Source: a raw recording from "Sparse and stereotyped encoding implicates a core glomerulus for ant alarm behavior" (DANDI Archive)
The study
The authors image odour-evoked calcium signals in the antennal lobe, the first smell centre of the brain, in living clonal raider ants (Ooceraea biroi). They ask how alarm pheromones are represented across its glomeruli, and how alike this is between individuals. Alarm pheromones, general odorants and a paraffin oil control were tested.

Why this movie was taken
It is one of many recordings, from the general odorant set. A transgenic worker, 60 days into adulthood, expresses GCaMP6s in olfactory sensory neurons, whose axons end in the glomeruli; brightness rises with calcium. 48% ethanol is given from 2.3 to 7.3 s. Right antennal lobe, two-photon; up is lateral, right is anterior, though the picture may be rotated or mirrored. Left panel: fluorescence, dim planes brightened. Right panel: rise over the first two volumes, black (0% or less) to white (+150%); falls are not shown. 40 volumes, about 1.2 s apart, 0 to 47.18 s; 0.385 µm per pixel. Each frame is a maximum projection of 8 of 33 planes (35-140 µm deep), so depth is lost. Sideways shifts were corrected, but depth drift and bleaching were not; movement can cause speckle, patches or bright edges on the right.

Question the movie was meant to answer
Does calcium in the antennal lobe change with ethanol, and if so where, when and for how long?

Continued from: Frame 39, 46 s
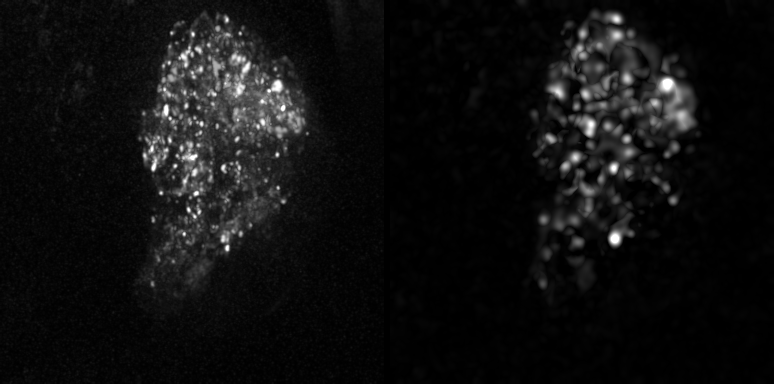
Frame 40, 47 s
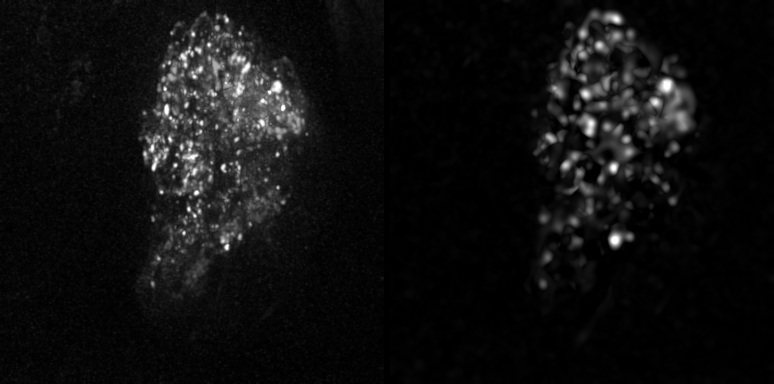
The lobe is still displaced as the recording ends, nearly 40 s after ethanol stopped, so the rises again mostly reflect off-depth axons. Most sit where they were at 46 s: the anterolateral spot and region, the anteromedial spot and a smooth central rise around a dark centre. The medial ring-like terminals remain lost. This eighth excursion has lasted at least three volumes, like the sixth.

Small movement probably continues. The posterolateral wedge shrinks and dims, the medial haze fades, and a faint fibre-like streak appears beyond the medial border. The posterior-edge patch, a separate structure, stays at baseline.

Overall, this trial probably contains a small ethanol response. The posterior-edge patch rose during ethanol, peaked near 36% about a second after it ended, was gone by 16 s and did not recur at either depth. An anteromedial glomerulus brightened briefly at 6 s. Both also rise in another ethanol recording from this ant, so sensory input explains them better than movement, although depth shifts hide their exact course. The widespread rises recurred long after ethanol with lobe movement and cannot count as odour responses.

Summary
Olfactory sensory neurons carry odour signals from the antenna to glomeruli in the antennal lobe. Receptor-driven firing lets calcium into their axon terminals, where GCaMP6s reports sensory input but not the lobe's output. At rest (0 s), the terminals form puncta and partial rings, plus an evenly lit anterolateral region.

The lobe then alternated between two main views. Near resting depth, the medial ring-like terminals were sharp and rises were few and weak. In eight excursions (about 2-4, 8-10, 19, 25-27, 30-31, 34-36, 40 and 45-47 s; the one at 40 s partial), those rings blurred and scattered rises appeared, usually with the same anterolateral spot and anteromedial patch. Several ended within one volume, probably too fast for GCaMP6s decay, so these rises mostly reflect off-depth axons. At 29 and 38 s the lobe passed slightly beyond rest in the opposite direction. One compact posterior-edge rise behaved differently: it appeared at 5 s, during ethanol, persisted in both positions, peaked near 36% at 8 s and was gone by 16 s. An anteromedial glomerulus brightened by about 40% at 6 s. The last excursion was unfinished when recording stopped.

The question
Probably yes, in a few places. The posterior-edge patch rose from 5 s to about 15 s, with a gradual fall after ethanol ended. It stayed at baseline in every later displacement, which argues against movement. The anteromedial glomerulus rose at 6 s, with a weak return at 12 s. In a second ethanol recording from the same ant both sites rise in or before the 5 s volume, and the anteromedial one is the strongest. With 3-hexanone in this ant, the anteromedial glomerulus also responds, but the posterior edge does not. Widespread rises at 2-4 and 8-10 s cannot count as responses, because similar ones recur long after ethanol, at 30 and 47 s, as the axon pattern changes. Depth movement hides the full extent and time course, and with a two-volume baseline and no paraffin oil trial examined, the response remains likely rather than proven.

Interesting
1. The lobe moves repeatedly at irregular intervals, unrelated to ethanol. Its parts do not shift together: the anterolateral side leads at 30 s and the medial end at 39 s. Tilt or deformation could cause this, but so could movement partway through the 1.2 s plane-by-plane scan. Muscle or gut contractions are a guess for the source. Film the body during imaging, with a calcium-independent red marker and faster volumes.

2. Resting terminals often ring darker centres (17 and 38 s), whereas the anterolateral region is more evenly lit. Sensory axons may occupy the glomerular rim, with other neurons in the core, and the evenly lit region may be innervated differently. The pattern is clear, but its meaning is uncertain, since projection merges planes. Test it with high-resolution stacks labelling sensory and projection neurons.

3. The two sites differ in time course: the posterior edge stays raised for about 8 s after ethanol, while the anteromedial glomerulus fades within a volume or two here yet stays raised much longer in the second recording. Lingering odour, adaptation, slow sensor decay or hiding by depth shifts could explain this. Confidence that the posterior edge responds is moderate to good. Repeat ethanol and paraffin oil trials, tracking both glomeruli in three dimensions and measuring odour delivery.

